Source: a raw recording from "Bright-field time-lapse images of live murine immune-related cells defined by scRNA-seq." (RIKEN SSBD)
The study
The depositors filmed single live mouse cells in bright field, then isolated each with an automated cell picker and profiled it by single-cell RNA sequencing, which gave its type. One set covers three cell lines (T cell, leukemia, hematopoietic progenitor), the other primary blood CD4+ T, CD8+ T and B cells. The collection pairs label-free movies with sequencing-defined cell types.

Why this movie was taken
It is one recording of many, not chosen for any event. It shows one cell assigned to the hematopoietic progenitor line, from the three-line set, imaged as a mixture (inferred from the file name). Nikon Ti2-E, 20x objective, one focal plane, no marker; grey level is optical contrast and depends on focus. There are 30 frames, 1 min apart, 0 to 29 min, with no frames dropped or averaged. The field is 32 x 32 µm, enlarged fourfold from 100 x 100 pixels (0.08 µm per pixel as shown), so fine detail is limited. The crop appears re-centred on the cell, so travel cannot be read. Any other cell in view is of unknown type. No treatment is recorded; medium, temperature and substrate are unknown.

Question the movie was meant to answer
No specific question is stated; it can be asked what the cell's outline, shape and internal texture look like over 29 min, and whether they change.

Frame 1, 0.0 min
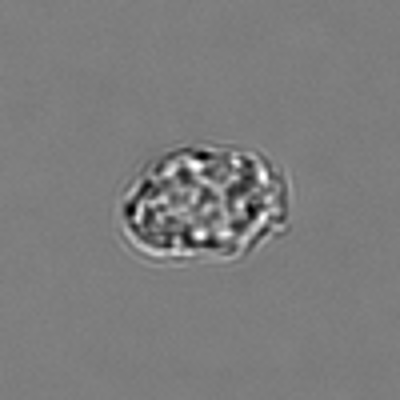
This is a single mouse cell assigned to a hematopoietic progenitor line, a self-renewing precursor of blood cells. In such cells, a large nucleus typically fills much of the volume, with mitochondria, vesicles and granules packed into the cytoplasm around it. Beneath the membrane lies a thin actomyosin cortex. Its tension rounds the cell up, while local actin polymerization or weakening of the cortex lets the surface push out as ruffles or blebs. With no marker, contrast comes only from refractive index and focus, so the recording can test how outline and internal texture change over half an hour, but not which molecules drive the change.

At the start the cell is intact and not at rest as a sphere: it is about 13 by 9 µm, with one broad, smoothly curved end and an opposite end carrying a small, uneven protrusion beside a flattened stretch of margin. That asymmetry suggests a cortex under uneven tension, perhaps a polarized cell with a ruffle or a retracting tail, though one frame cannot say which end leads. The interior is densely granular, and a faint curved line across it may be part of the nuclear envelope or a fold, but no nucleus can be outlined confidently. There is no cleavage furrow and no obvious fragmentation.

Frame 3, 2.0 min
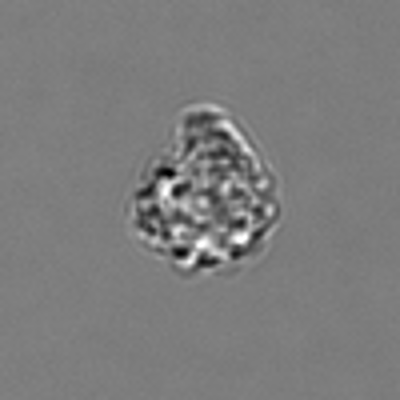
The progenitor has moved from modest edge remodelling to pushing out a large pseudopod. At 1 min the body is compact, the small protrusion seen earlier has merged into a blunt, angular margin, and no lobe is present. By 2 min a rounded lobe stands about 4–5 µm out from one long side, so it formed within about a minute, fast but plausible for a leukocyte-like cell.

The lobe has finer, weaker texture than the body, where the coarse, high-contrast granules remain. This suggests a front filled with actin meshwork that keeps large organelles out, with actomyosin contraction elsewhere probably helping to drive cytoplasm forward. A large bleb could extend this fast too, and a tumbling cell could bring an existing protrusion into view. The new front arises away from the earlier protrusion, so that protrusion did not mark a stable leading end. The curved internal line is no longer recognizable, which weakens its reading as nuclear envelope, although focus may also have changed.

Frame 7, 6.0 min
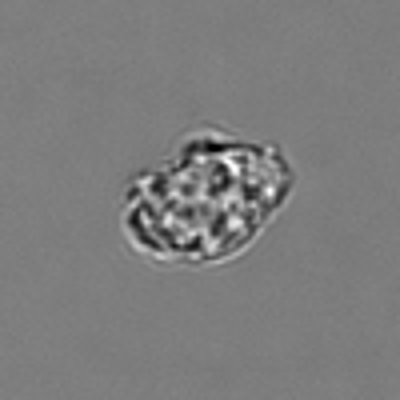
The progenitor has not kept the protrusion as a stable front. Most of it is lost by 3 min, leaving a cap about 2–2.5 µm high that lingers through 5 min and flattens to a shallow bulge by 6 min. This fast-then-slow loss fits actin in the lobe disassembling or the cortex contracting. It leaves a bleb more plausible than my earlier wording allowed: in other cells, blebs swell within a minute and shrink over a minute or two as actomyosin rebuilds beneath the membrane. The dark boundary between cap and body at 3–4 min could be such a cortex, or simply the edge of the granular cytoplasm. Because the view follows the cell, the body may also have advanced into the lobe.

Meanwhile the body becomes lemon-shaped, with drawn-out ends, then a tilted oval about 14 by 9 µm, elongated across the lobe's axis. Cortical tension has probably been redistributed, though rolling could contribute. The granules rearrange, but the outline stays intact.

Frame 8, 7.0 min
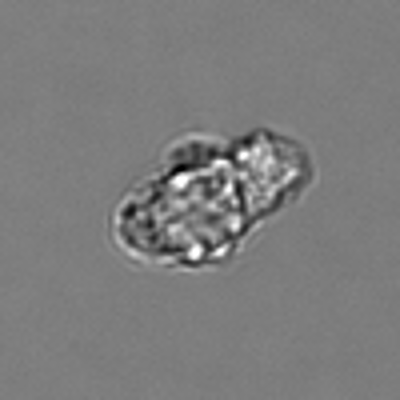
The progenitor is pushing outward at two places at once, so the shallow bulge at 6 min was a pause in surface activity, not its end. One end of the oval has become a broad, blunt lobe about 5–6 µm long. Finer-textured cytoplasm already occupied that end at 6 min, and the whole cell has lengthened by only about 2.5 µm, to about 16–17 µm, so the lobe is partly new growth and partly the old end newly set off from the body. Its irregular edge suits an actin-driven pseudopod, with contraction of the body probably helping to fill it.

Beside it, the bulge left where the first lobe stood has swollen into a smooth, pale dome about 2–2.5 µm high, with a dark line across its base. The same patch of surface is therefore probably protruding again. The dome looks more like a bleb, pressure lifting membrane off the cortex, though a thin ruffle is possible. The dark arc between lobe and body may be a contractile neck, the nuclear edge or a fold. Cytokinesis is unlikely: there was no gradually deepening furrow, and the lobe's texture differs from the body's.

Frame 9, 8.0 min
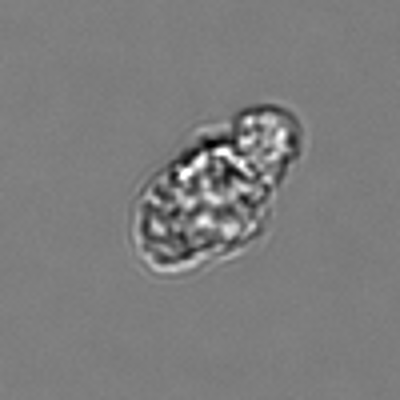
The progenitor keeps its end lobe but remodels it, while the side dome mostly collapses. The broad, irregular lobe has become a smooth, rounded knob about 5–5.5 µm across, notched where it meets the dome and continuous with the body on the other side. Cortical tension has probably rounded it under internal pressure, so my reading of it as an actin-driven pseudopod is now less secure; a bleb-like or mixed protrusion fits as well. Its texture is coarser, so vesicles or granules may have flowed in, though a focus shift could also sharpen them.

The dome shrinks to a low rim, about 1 µm high, over the dark line at its base. Such quick loss suits a bleb being pulled back by a rebuilt cortex, perhaps with its fluid returning to the cell.

An oblique boundary still separates body from knob, so it is probably a real structure, either a cortical constriction or the nuclear edge. The whole cell has also tilted, so some of the change may be rolling.

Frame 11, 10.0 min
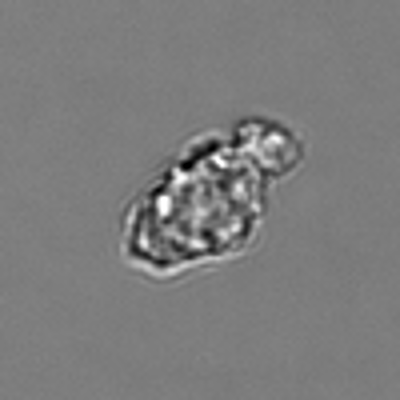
The progenitor is narrowing the base of its end knob rather than reabsorbing it. At 8 min the knob ran into the body on one side; by 9 min its margin is angular and that side is indenting, and by 10 min notches on both sides define a neck about 4 µm wide. A ring of cortical actomyosin may be tightening there. The knob has now lasted 3 min, longer than the first lobe kept its full height, so a simple bleb is less likely. It could be a stabilized pseudopod or a uropod-like tail, but without travel its polarity is unknown. A bright rounded spot inside may be a vesicle.

The side dome swells again at 9 min to about 2 µm, then partly subsides. This site is therefore repeatedly active, perhaps through weak cortical attachment or a fluctuating ruffle. The opposite end sharpens into a corner, while an indentation along the body at 9 min smooths out. The straight oblique line seen at 8 min has gone, so I gave it too much weight as a lasting structure.

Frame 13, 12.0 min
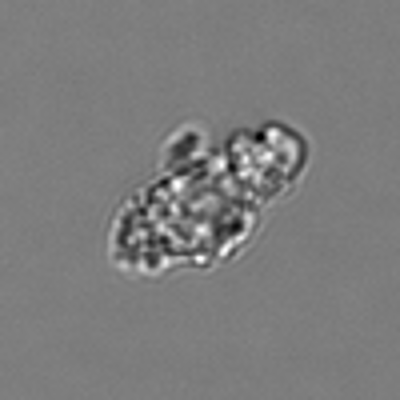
The progenitor is feeding its knob rather than pinching it off. At 11 min the neck becomes broad, with granular cytoplasm bulging beside it. By 12 min the knob has grown from about 5.5 by 4.5 to 6 by 6.5 µm, and coarse granules fill it up to a clearer rim at its tip. Contraction of the body probably drives cytoplasm and organelles through, although a focus change could exaggerate the granularity. I read the neck too readily as a steadily tightening ring: the waist is notched again at 12 min, so it seems to fluctuate.

At the side site, the low rim grows over two minutes into a narrow, leaning, granule-free projection about 3 µm tall. That shape and steady growth favour an actin-supported ruffle or finger over the simple bleb I preferred, though an elongated bleb remains possible.

The opposite end loses its sharp corner and becomes knobbly, and the cell lengthens to about 18–19 µm. The dark arc enclosing much of the body at 11 min is gone by 12, so it cannot be assigned to the nucleus.

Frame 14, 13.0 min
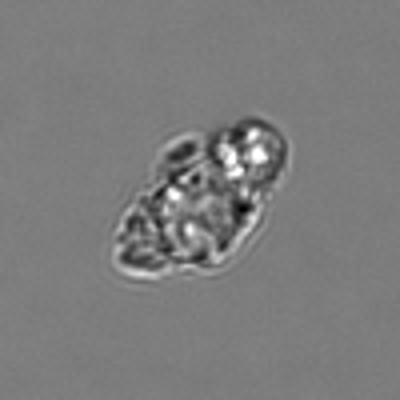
The progenitor has pulled in slightly and rounded its knob, while the opposite end starts to spread. The cell shortens by about 1 µm, to 17–18 µm, and the knob goes from lumpy to nearly circular, about 6 µm across, as if cortical tension were evening out its surface. Its many granules now appear as a few large bright bodies. Vesicles could have clustered, but the thicker dark rim suggests the knob also moved out of focus, perhaps lifting off the substrate, so fusion cannot be inferred.

At the far end, the knobbly margin becomes a smooth, granule-poor lobe, set off from the coarser body by a dark boundary. Actin-driven spreading or a broad bleb could produce this, so both ends remain active and neither is clearly the front.

The side projection persists but becomes lower and broader-based, about 2.5 µm high. It is probably folding back against the cell, which suits a flexible ruffle better than a stiff finger.

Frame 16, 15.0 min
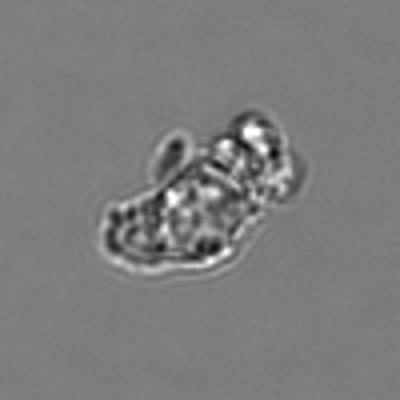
The progenitor is breaking up the smooth contour of its knob into several smaller bulges. At 14 min the knob lengthens to about 7 µm and a low dome, roughly 1 µm high, appears at its tip. By 15 min it has two rounded, granule-containing lobes and, on the outer flank, a pale, granule-free cap. The cap suits a new bleb, and cortical tension within the knob has probably become uneven. Vigorous blebbing can accompany apoptosis, but no fragments separate and the cell stays about 17 µm long.

A dark line across the neck at 14–15 min again sets the knob apart, probably a constriction or fold.

The opposite lobe fills with granules and becomes continuous with the body, so cytoplasm has likely followed its expansion. One bright body beside the side projection's base persists, perhaps a large vesicle, so the interior is not wholly reshuffled.

The side projection stands up again, narrow and 3–4 µm tall, so I was wrong to expect it to fold away. Pivoting on a lasting base favours an actin-supported ruffle or finger.

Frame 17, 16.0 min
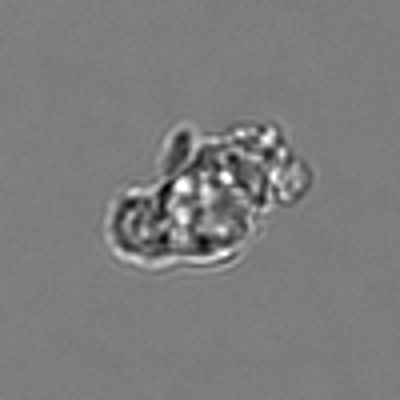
The progenitor is drawing the main knob back toward its body while the newest bulge on the knob's flank keeps growing. The two rounded lobes at the tip collapse into a low, knobbly margin, and the line across the neck disappears, so the knob is now broadly continuous with the body on the side facing the projection. On the other side, a notch remains. Cortical contraction has probably pushed cytoplasm out of the lobes, partly back into the body and partly into the flank.

The flank cap, pale and granule-free at 15 min, is now a rounded lobe about 3–3.5 µm across with internal texture and a thin dark edge. Expansion first and contents later suits a bleb filling, though a focus change could also reveal granules.

The opposite end rounds up behind shallow indentations on both sides, hinting at a mild second waist. The side projection barely changes, staying narrow and about 3–3.5 µm tall. That stability amid rapid remodelling further favours internal actin support. No fragments separate.

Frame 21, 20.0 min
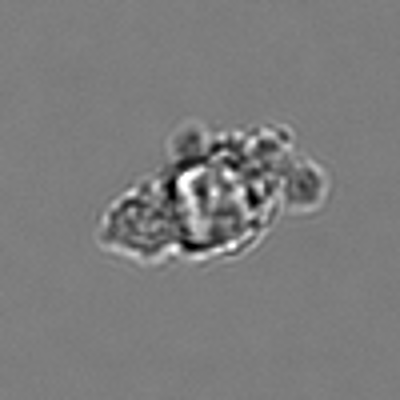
The progenitor is stretching its two ends around a compact central body, lengthening by about 2 µm to about 18 µm. The end opposite the knob stays rounded through 18 min, then tapers to an angular tip by 20 min, with a sharper notch where it meets the body. Its internal contrast falls by about a third as it tapers. Coarse granules have probably been squeezed back toward the body, or the end has thinned. Local actin protrusion, or pulling against an adhesion, could reshape it this way.

The knob's flank lobe shrinks to a ragged point by 19 min, and a smooth, granule-poor lobe about 3.5 µm across stands there a minute later. Retraction followed by rapid reinflation suits repeated blebbing at a weak patch of cortex. The side projection shortens and broadens into a pale dome about 2–2.5 µm high, so I relied too much on stable actin support.

A rounded central domain, about 6–7 µm across, shows a bright, dark-edged boundary at 17 and again at 19–20 min. It may be the nucleus, but its interior is no smoother than the cytoplasm in the ends, and thickness and focus could also produce that edge. No fragments separate.

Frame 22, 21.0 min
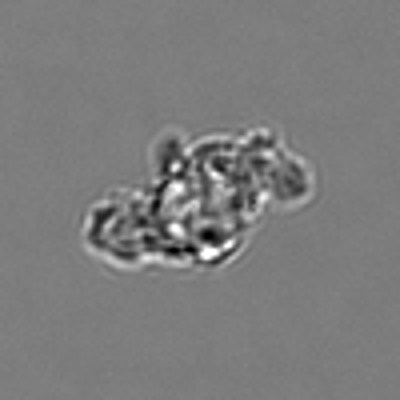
The progenitor is smoothing the necks between its parts while changing little in length, still about 18–18.5 µm, so this minute is redistribution more than extension. The end opposite the knob loses its angular tip and becomes blunt, and the notch on one side of its base becomes a shallow dip. That quick loss suits relaxing local tension or a released attachment. Coarser contrast also returns within that end, as if cytoplasm had flowed back into it, though focus could contribute.

The knob's flank lobe stays granule-poor and reaches as far out as before. Only its inner boundary blurs and its base broadens into the knob. The neck has probably relaxed without the lobe retracting, although a slight roll could also hide its base. The side dome becomes a little narrower, with a bright body at its base, perhaps a vesicle. Beside it, the beaded margin becomes a smooth, shallow arc.

The central domain's continuous bright edge breaks into separate patches, leaving a dark boundary mainly on the side toward the blunt end. This weakens my nuclear reading: that edge may owe more to thickness and focus. The outline remains intact.

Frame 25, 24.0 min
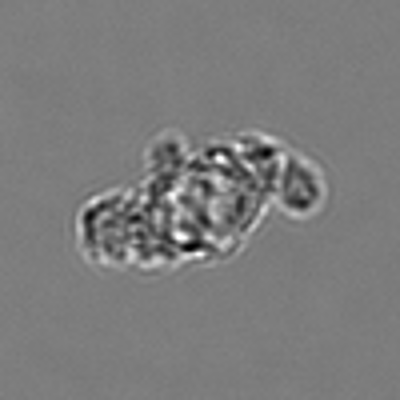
The progenitor is keeping its flank lobe as a distinct protrusion while smaller bulges cycle around it. The lobe's base sharpens again at 22 min and notches by 23. By 24 min the lobe is a hooked finger about 3 by 4.5 µm, darker inside, reaching farther out than before and lasting longer than the first lobe kept its full height. A rebuilt cortex has probably stabilized it, with contraction at its base.

Beside it, a small bulge on the knob rounds up and flattens by 24 min. On the opposite end, a roughly 2 µm bud stands out at 23 min and is gone a minute later, as expected of a bleb. That end is then blunt and finely granular, without the coarse, high-contrast bodies of the central region, and the cell reaches about 19.5 µm. The side dome rounds up over a narrower base.

The rounded central domain is clearer again at 22–23 min, which partly restores the nuclear reading, although its interior is as coarse as the surrounding cytoplasm. A small ring inside it at 23 min could be a nucleolus or a vesicle, but does not persist.

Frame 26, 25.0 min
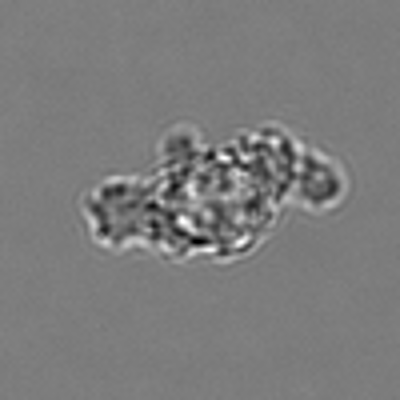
The progenitor is setting the end opposite the knob more sharply apart from its body. A minute ago that end was broad and merged smoothly with the body. Now its margin is concave on one side, it is about 5 µm across with an angular tip, and the body widens just behind it. The end's interior was already poor in coarse granules and changes little, apart from a smoother patch near its middle, so there is no strong sign of a fresh outflow of organelles. A local cortical constriction at its base probably bends the outline, leaving an actin-rich or flattened extension whose corners may be small ruffles or adhesion points.

At the knob, granular cytoplasm bulges up beside the flank lobe. That lobe turns from a hooked finger into a rounder bud about 3 µm across, still necked and attached, which supports its being a stabilized protrusion. The side dome persists with little change. Granules now obscure the central domain's edge, so the nucleus remains unresolved. Length is about 20 µm, and no fragments separate.

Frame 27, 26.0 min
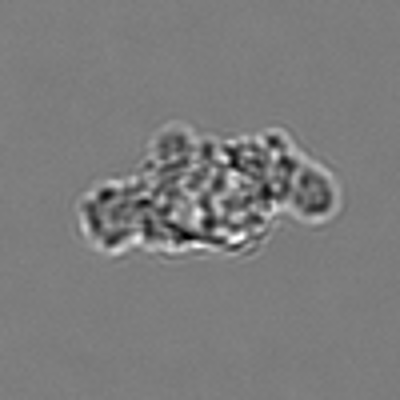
The progenitor is evening out its outline while keeping its main protrusions, so this minute is mostly local tightening and refilling. On the knob, the granular bulge beside the flank lobe subsides to a small corner. The notch between them opens into a nearly straight margin, while the notch on the lobe's other side remains. Cortex or membrane is probably pulled taut from corner to lobe, although a slight roll could also hide the notch. The lobe stays 3–4 µm across and gains a little internal texture, so it remains attached and may be admitting cytoplasm.

The opposite end loses its ragged corners and becomes blunt and rounded, still about 5 µm wide and poor in coarse granules. Those corners were therefore short-lived, more like small ruffles than firm adhesions. The side dome broadens slightly at its base.

A dark line along the body's opposite margin lengthens, perhaps a surface fold. The cell remains about 20 µm long and intact, with no nucleus resolved.

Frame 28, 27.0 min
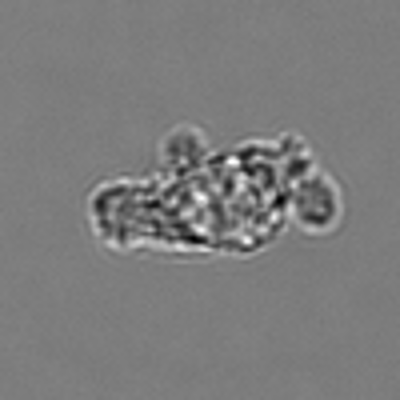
The progenitor is drawing in part of its body margin, leaving its protrusions standing out more sharply; tightening of the cortex around the body is the likely cause. Between the side dome and the knob's corner, the knobbly margin becomes a smooth edge underlain by a dark line and draws in by roughly 1 µm beside the dome. The dome, broad-based a minute ago, is now a rounded, weak-textured bud about 3 µm across on a narrower base. Local contraction around the base probably accounts for this better than fresh inflation, because the bud itself hardly enlarges, although a slight roll could also expose its sides.

The flank lobe likewise rounds up behind deeper notches, including the one that had opened into a straight margin at 26 min, so that tautness was only transient. A bright band crosses much of its base, but no clear separation is visible. The corner beside it becomes a small, pale bulge, perhaps a new bleb.

At the opposite end, the notch on one side smooths into a nearly straight margin while the end stays blunt. The cell remains about 20 µm long and its projected area falls by only about 2%, so this is reshaping of the surface rather than overall retraction.

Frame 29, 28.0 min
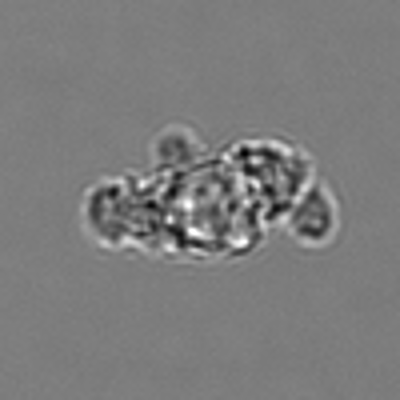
The progenitor's knob swells and fills with granules, so the previous minute's drawing-in there has given way to expansion. The small, pale corner bulge is swallowed as the knob rounds into a smooth lobe about 6–7 µm across. On the margin away from the side dome, a deep notch now cuts in between knob and body. Contraction at that waist and around the body probably pushes contents forward, as in the earlier knob-filling.

The swelling knob presses against the flank lobe, which becomes teardrop-shaped behind a continuous bright band. The band may be a pinched base or simply the knob's edge overlapping it, so detachment cannot be claimed.

The opposite end also rounds up, with shallow notches on both sides of its base. The side bud narrows slightly but keeps its height, so it is not being withdrawn.

Between the two ends, the rounded central domain, about 6 µm across, reappears with a thin, dark upper boundary. Its recurrence at a similar size again favours a nucleus, without proving it.

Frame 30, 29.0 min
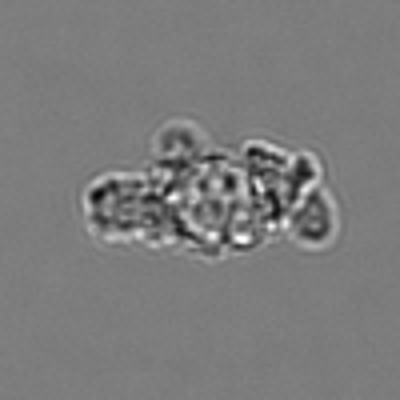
The progenitor is buckling its knob, so the smooth swelling of a minute ago was not sustained. The knob's dome becomes a flatter, slanted margin with a sharp step down to the body and a new notch that sets off a bump about 2 µm wide beside the flank lobe. The deep notch on its other side becomes shallower. Uneven cortical contraction has probably pushed some cytoplasm back toward the body.

The side bud becomes a little wider and rounder, about 3 µm tall, and a low, pale bulge appears on the body's opposite margin, probably a new bleb. The far end squares off. The flank lobe remains, and its attachment is still unresolved.

The central domain stands out with a more continuous bright edge and dark spots inside. That strengthens the nuclear reading, though the spots could be nucleoli or overlying granules.

Over 29 min the cell has lengthened from about 13 to 20 µm through repeated local remodelling, and its projected area has grown by about half without a matching loss of width. The cell has therefore probably flattened or spread as well as changed shape, although swelling cannot be excluded from one focal plane. There is no completed division or clear fragmentation, and cell health and migration direction remain undetermined.

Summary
This cell, from a hematopoietic progenitor line, probably reshapes itself by contracting its actomyosin cortex, pushing granular cytoplasm into regions where the surface yields or actin drives it outward. At 0 min it was a compact oval, about 13 by 9 µm. A side lobe formed by 2 min and shrank to a low bulge by 6 min. At 7 min an end knob stood out and the bulge at the first lobe's site swelled again into a dome. The knob narrowed at its base (10 min), filled with granules (12 min), broke into bulges (14–15 min) and partly drew back (16 min). The opposite end spread from 13 min, then tapered and lost coarse texture by 20 min, when the cell was about 18 µm long around a rounded central domain. A bulge on the knob's flank appeared at 15 min, shrank by 19 min, and re-formed by 20 min as a lobe that became necked and persisted, while smaller bulges came and went. At 28–29 min the knob swelled, then buckled. The cell ended about 20 µm long with a projected area about half as large again as at the start, so it probably flattened or spread. It showed several lobes, no completed division and no clear fragmentation.

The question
The movie answers the outline and shape part clearly: they change almost every minute, from a compact oval (0 min) to an oval with a knob (8 min), a lobed body with a narrow side projection (16 min) and an elongated body with granule-poor protrusions (25 and 29 min). It answers the texture part only partly. The interior stays granular, and coarse texture becomes weaker in the far end between 16 and 20 min and mostly stays weak, but a single focal plane cannot separate organelle movement from thinning, rolling or defocus. The nucleus is never certain. This behaviour is not shared by every cell of the line: three others from the same collection jitter and form small bulges but stay rounded, with no comparable lengthening or area gain. A few unmarked cells cannot show how common it is, nor reveal its cause, the cell's health or its migration direction.

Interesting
1. The side site appears to protrude repeatedly from 2 to 29 min, as lobe, cap, dome, narrow projection and bud. It could be a patch of weak membrane–cortex attachment or a local actin-nucleation site. I am moderately sure that the site persists, since it keeps its place between the two ends, but not of the mechanism. Faster imaging of labelled actin, ezrin and membrane would show whether actin precedes or follows protrusion.

2. Most small bulges shrink within minutes, but the flank lobe lasts from 20 to 29 min behind a neck. In other cells, blebs usually retract within 1–2 min [PMC4632591], and in human embryonic stem cells apoptotic blebs retract more slowly than healthy ones, about 64 s against 22 s [PMC6414319]. The lobe outlasts both, so it could be a protrusion stabilized by rebuilt cortex, a uropod-like tail or early damage. Its persistence is fairly secure; its identity is not. Annexin V with a viability dye, myosin labelling and longer uncropped tracking would distinguish these.

3. A central domain of about 6–7 µm recurs at 17, 19–20, 22–23 and 28–29 min. It may be the nucleus, dividing the cytoplasm and limiting organelle flow. Its recurring size supports this, but its interior is no smoother than the cytoplasm around it, and it lies where the body is probably thickest. I have low to moderate confidence that it is nuclear, and less that it is a barrier. A live DNA dye, organelle labels and z-stacks would test both.

